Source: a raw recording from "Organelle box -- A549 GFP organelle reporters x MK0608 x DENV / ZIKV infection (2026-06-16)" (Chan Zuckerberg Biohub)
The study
Live A549 human lung adenocarcinoma cells, each well with one GFP organelle marker and one mCherry virus reporter, are imaged in 3D every 6 h, with or without dengue or Zika virus, and with MK-0608 (an inhibitor of viral genome replication) or its solvent DMSO.

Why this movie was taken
It is one of 9 fields of the uninfected, 30 µM MK-0608 condition, a drug control without virus, to set beside uninfected DMSO and dengue-infected wells. Fields may overlap and are not independent replicates. Top left: GFP-G3BP1 (stress granule marker), a maximum projection that may not span the full cell depth. Top right: label-free phase, one plane. Bottom left: mCherry pAL40, a dengue infection sensor; from general knowledge, such sensors are anchored in the endoplasmic reticulum and move into the nucleus when cut by viral protease. Bottom right: merge, GFP green, mCherry magenta. Four frames at 0, 6, 12 and 18 h after the first; 0.353 µm per pixel. Fluorescence is shown at gamma 0.7 with fixed contrast, and bright parts can saturate. No bleaching, drift or focus correction was added; cells can move, divide or detach unseen between frames.

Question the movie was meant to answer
Without virus but with the drug, how do G3BP1, the sensor and the cells look over 18 h, and does anything change?

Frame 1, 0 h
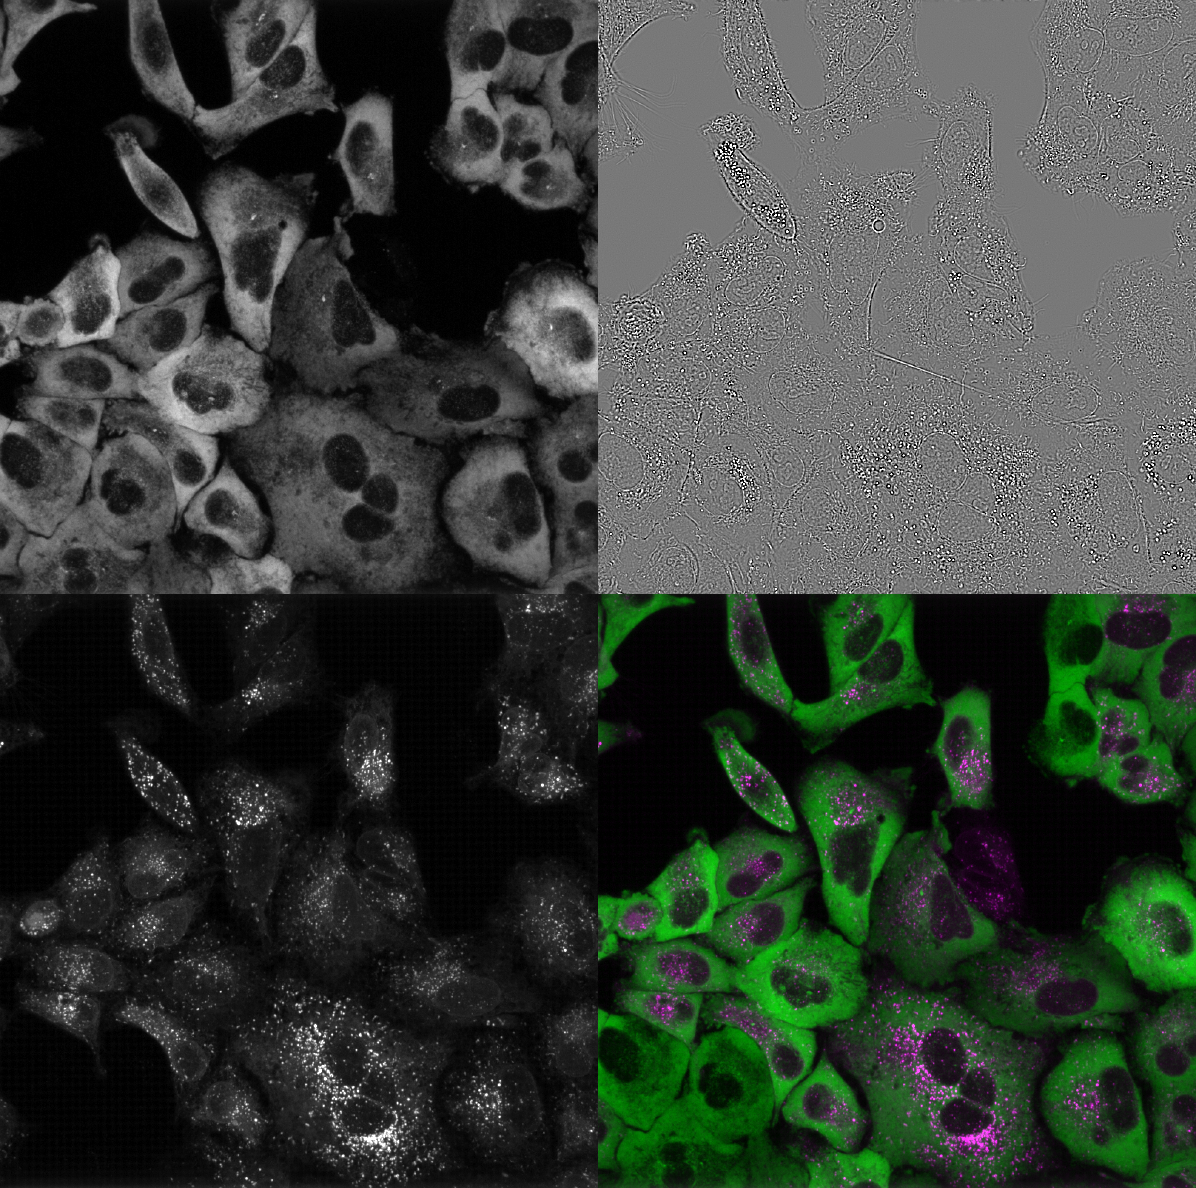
These A549 cells are a test of what the drug does to the host alone. G3BP1 is an RNA-binding protein that normally stays dispersed in the cytosol. When translation initiation stalls, for example through eIF2α phosphorylation, released mRNA drives it to condense into stress granules. The sensor should stay tethered to the ER until dengue protease cuts it and frees mCherry to enter the nucleus. MK-0608, a nucleoside analogue, targets the viral polymerase. With no virus, any granules or nuclear sensor would point to drug, reporter or culture effects.

At this first time point the cells look largely unstressed. G3BP1 fills the cytoplasm smoothly and is kept out of the nuclei. A few cells hold small bright specks, too sparse to call a stress granule response. Most nuclei are darker for the sensor than the surrounding cytoplasm, and several carry a faint sensor rim, as expected if it is uncut and held in the nuclear envelope and ER. Its brightest signal, though, is in puncta beside the nucleus. These are probably lysosomes, where mCherry keeps fluorescing [PMC3931630], or aggregates of overexpressed protein. The exception is one compact, rounded cell with patchy diffuse sensor over its nuclear area; it is probably unhealthy or simply thick, so this is weak evidence of cleavage.

Reporter levels differ between cells: a patch with two sensor-outlined nuclei, probably two adjoining cells, has almost no GFP-G3BP1, and several cells show the reverse. A very large cell with about three nuclei, probably from failed division, is richest in puncta. The cells are spread and attached, with open space to grow into.

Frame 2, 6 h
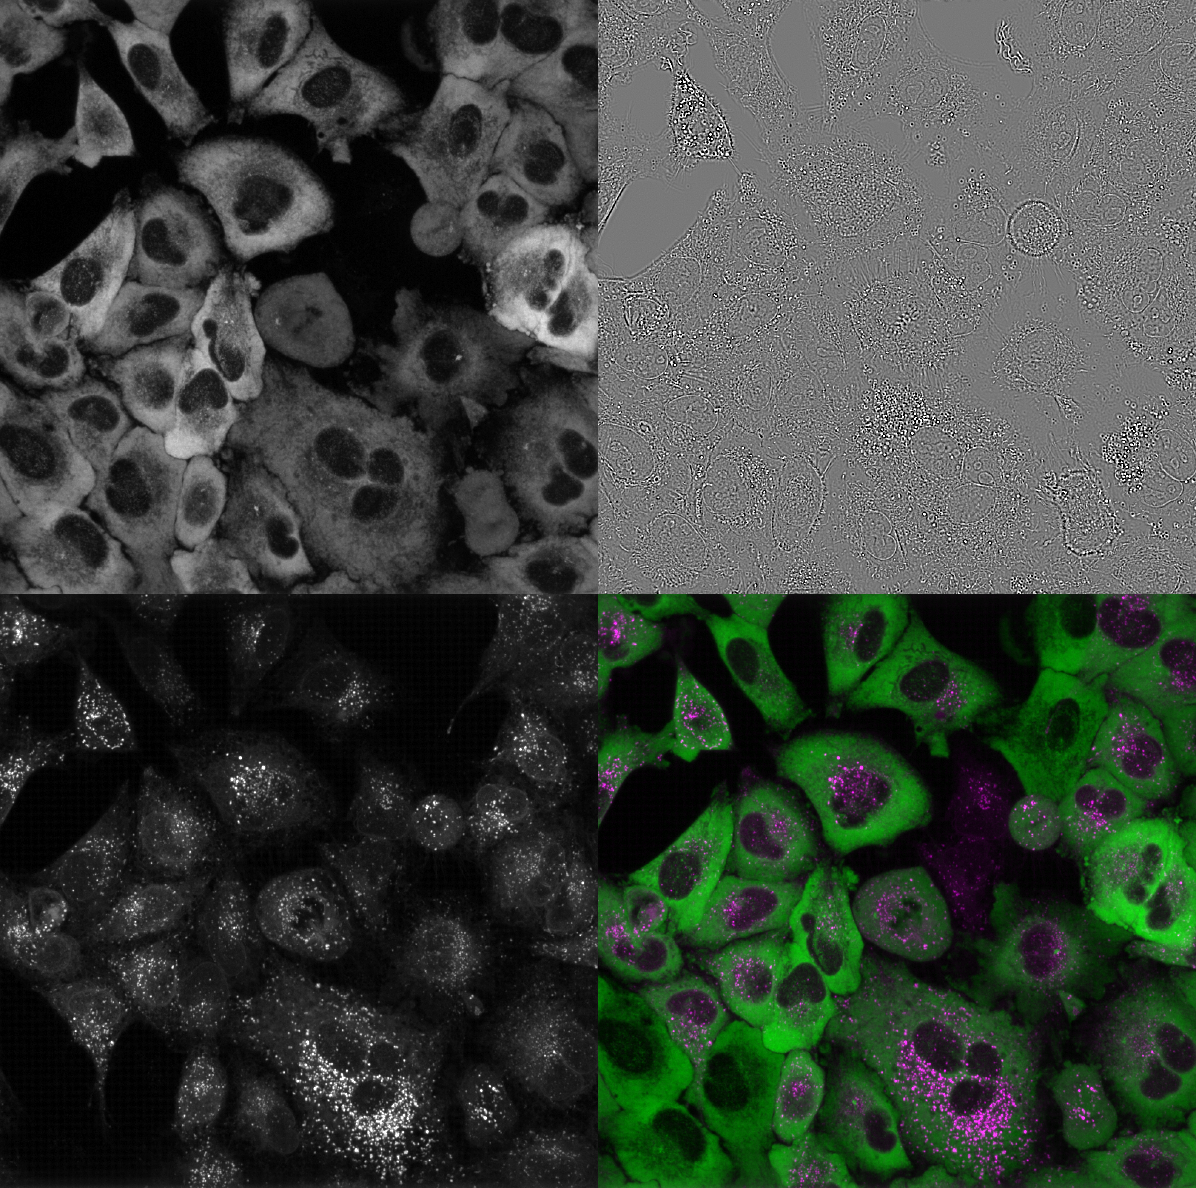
The drugged host cells are still cycling: at least three are in or near division. One partly rounded cell has lost its dark nucleus, and G3BP1 now fills it except for an irregular central patch. This fits prometaphase or metaphase, when the nuclear envelope has broken down and condensed chromosomes exclude the protein. Its sensor puncta ring the centre, probably because the spindle keeps organelles out. A smaller, spherical cell with a faint G3BP1-poor band across it is also likely mitotic, while one pinched at the waist is probably in anaphase or cytokinesis. That would argue against a complete mitotic block, though three cells cannot give a rate.

G3BP1 stays dispersed even in these cells, with only isolated specks elsewhere, so there is still no stress granule response. The sensor remains mainly in puncta and faint nuclear rims. One compact cell lying against a neighbour, probably the rounded one from 0 h, still has diffuse sensor pooled at one side; it looks unhealthy rather than infected, but one cell cannot settle that. In the trinucleate cell the puncta have gathered more to one side of its nuclei, their centre now about 12 µm away against about 5 µm before, suggesting organelle repositioning. Neighbours have migrated and rearranged the gaps. The single cell richest in G3BP1 now has an equally bright neighbour across a clear boundary, a daughter or an arrival from outside the field.

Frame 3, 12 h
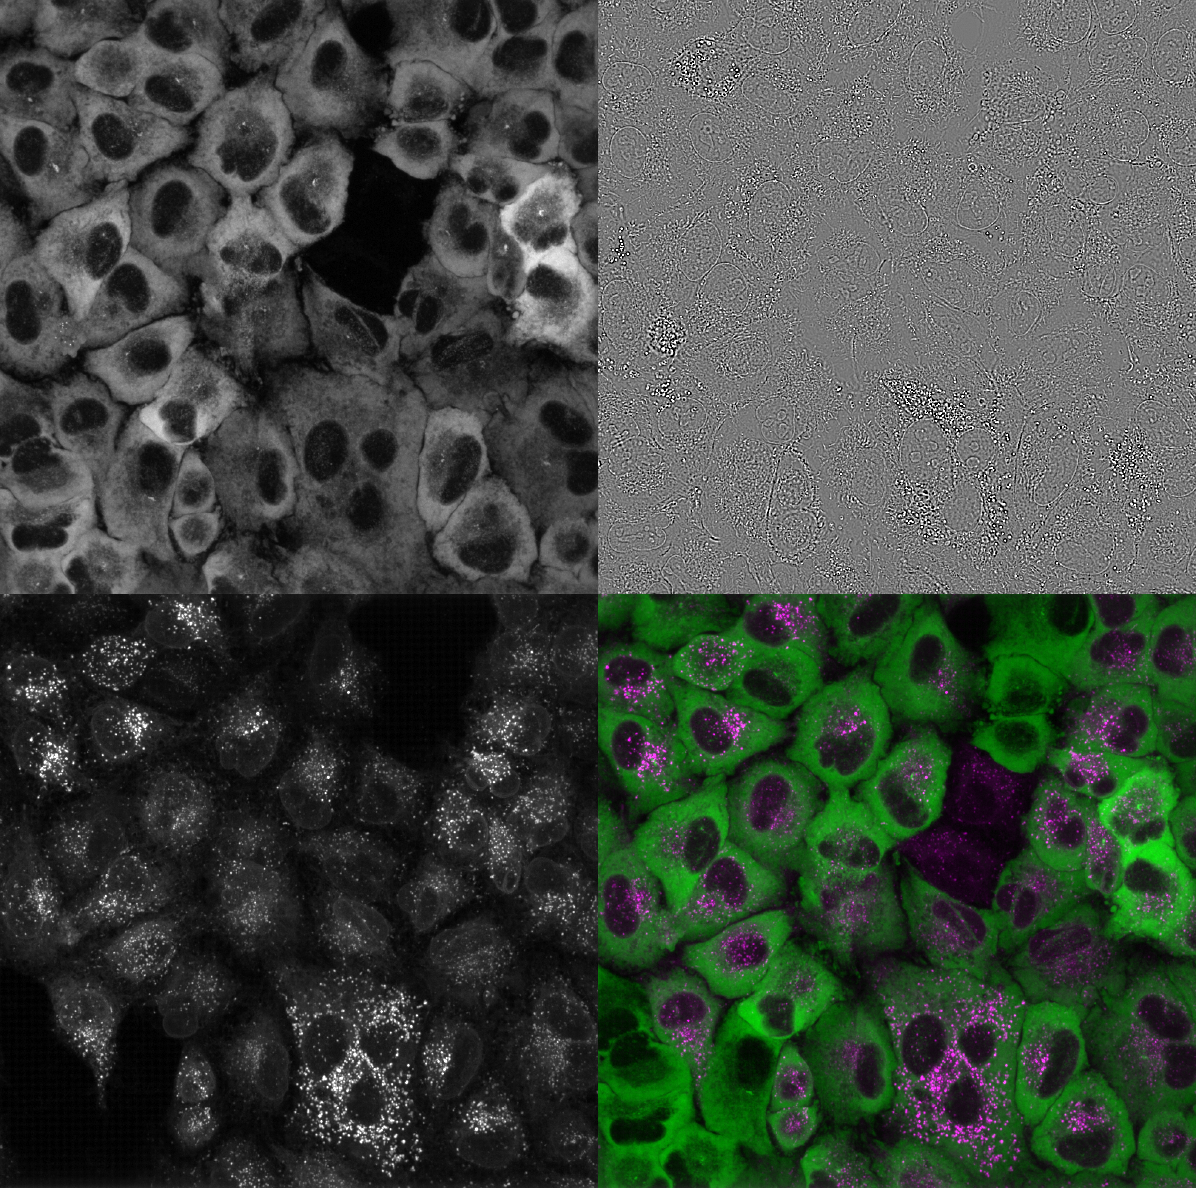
The drugged cells are completing division and filling the open space, so MK-0608 is not blocking proliferation outright. A single narrow cell near the trinucleate cell has been replaced by two small, touching cells, each with its own nucleus and sensor puncta, almost certainly sisters. A second small pair, lacking sensor, sits where one sensor-free cell lay at 6 h. Its members still face each other across a straight boundary with blebs at its ends, as expected just after cytokinesis. The pinched cell is gone, and two spread neighbours near its position are probably its daughters; the large mitotic cell has likewise given way to dim, spread interphase cells, though six hours is too long to trace them surely. Spreading, division and perhaps immigration have closed most gaps, taking cell cover from about four-fifths of the field to nearly all of it.

G3BP1 remains diffuse with isolated specks, so crowding has not triggered stress granules either. The one tight cluster of specks lies on a small, granular body near where the compact cell was, perhaps the remains of a dead cell. Nuclei remain largely dark for the sensor, and many still show a faint rim or crease. Because the nuclear envelope is continuous with the ER, this suggests that some uncut sensor is membrane-tethered as designed. The trinucleate cell remains undivided, and its puncta have spread around and between its nuclei, so their earlier one-sided clustering was temporary.

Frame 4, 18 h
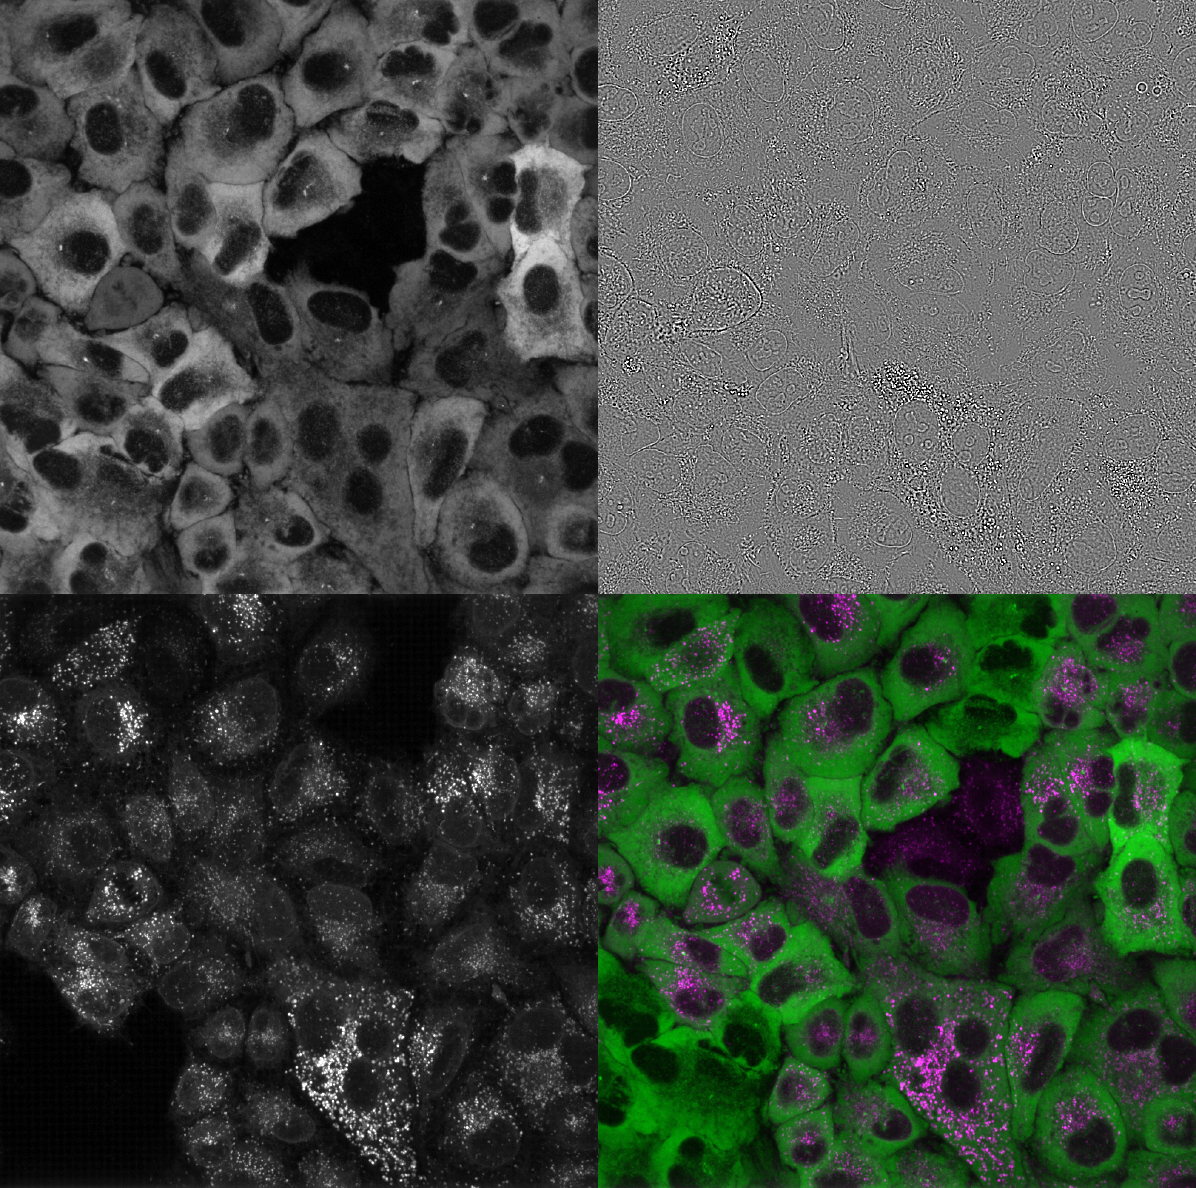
The drugged cells are still dividing at 18 h. One cell in the sheet has rounded up, and G3BP1 has spread through the former nuclear area while sensor puncta ring its centre, as in the mitotic cell at 6 h. Beside the trinucleate cell, two small matching neighbours have appeared, probably new daughters. Their parent is uncertain: the single cell that lay there at 12 h seems to survive a little farther along, with its puncta still on the same side of its nucleus. The earlier sisters have enlarged and spread, and the blebbing sensor-free pair has flattened too, so both resumed interphase growth.

The trinucleate cell has narrowed, and its puncta are again denser on one side, so their position fluctuates with cell shape. The sharp crease across one nucleus beside the G3BP1-dark patch has gone, suggesting reversible folding, although nearby nuclei stay indented and a sensor-free cell now shows a crease. That patch is occupied by sensor-bearing cells with little GFP-G3BP1, so it reflects patchy reporter expression rather than bare substrate. Several nuclei are lobed or fragmented, but similar nuclei occur in uninfected DMSO fields, so they cannot be blamed on the drug.

G3BP1 remains diffuse, and nuclear sensor stays typically about two-thirds of the level just outside the nucleus. Over 18 h, no visible stress granule response and no general false infection signal appeared with MK-0608 alone at the sampled times; slower cycling remains untested.

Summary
G3BP1 is a cytosolic RNA-binding protein that condenses into stress granules when stalled translation releases mRNA. The sensor should stay on the ER unless dengue protease cuts it; a similar published reporter works this way [PMC9640912]. With no virus present, the movie shows whether drugged A549 cells disturb either reporter by themselves.

At 0 h, G3BP1 is diffuse and excluded from nuclei, while the sensor lies mostly in perinuclear puncta, probably lysosomes or aggregates, with faint nuclear rims. At 6 h, one cell has lost its G3BP1-dark nucleus around an irregular central patch, as expected in prometaphase or metaphase, and two others look mitotic. By 12 h, two probable sister pairs sit together, one still blebbing, and division, spreading and perhaps immigration have made a near-continuous sheet. At 18 h, another mitotic cell and new probable daughters show that proliferation continues. A trinucleate cell persists undivided throughout, and its sensor puncta shift around its nuclei. G3BP1 never condenses broadly and the sensor does not generally enter nuclei; one compact, probably unhealthy cell at 0 and 6 h has diffuse sensor over or beside its nucleus.

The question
The movie answers partly. Within this field, neither reporter shows a general response. Nuclear sensor stays typically about 0.7 of the level just outside the nucleus at all four times, as in two uninfected DMSO fields. In a dengue field without drug the same measure reaches about 4 to 7 by 12 to 18 h, and some cells form bright G3BP1 granules, so both reporters can respond in this experiment. The culture does change: cell cover rises from about 73% to 99%, with mitotic cells at 6 and 18 h and likely new daughters at 12 and 18 h. These changes fit ordinary growth, and the DMSO fields fill similarly and also contain mitotic cells, lobed nuclei and G3BP1 specks.

The movie cannot show that the drug has no effect. A few fields from single wells cannot compare division rate, nuclear shape or puncta reliably, and the time of drug addition is not given. Stress granules that form and dissolve within 6 h would be missed.

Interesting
1. Reporter levels may be inherited. One cell very rich in G3BP1 at 0 h is followed by two bright neighbours from 6 h onward, and the GFP-poor, sensor-bearing patch and a sensor-free group also persist. This could reflect clonal differences in reporter expression or silencing, though the second bright cell could have entered from the field edge. Confidence is moderate; imaging every 10 minutes with lineage tracking would test it.

2. A few cells hold one or two bright, sometimes elongated G3BP1 specks near the nucleus at every time, and DMSO fields have them too, so the drug is not needed. They could be small RNA granules, reporter aggregates or centrosome-associated protein. Confidence is high that specks exist but low on identity; staining for eIF3, DCP1A and pericentrin would help, as would cycloheximide, which should dissolve true stress granules.

3. The trinucleate cell also carries dense phase granules that only partly match its sensor puncta: at 6 h they cluster on the opposite side of the nuclei from most puncta, and at 12 and 18 h a cluster persists at that end. It may hold separate stores, such as lipid droplets or lamellar bodies, alongside lysosomes. Confidence is low because phase is one plane; LipidTOX, ABCA3 and LAMP1 staining would distinguish them.

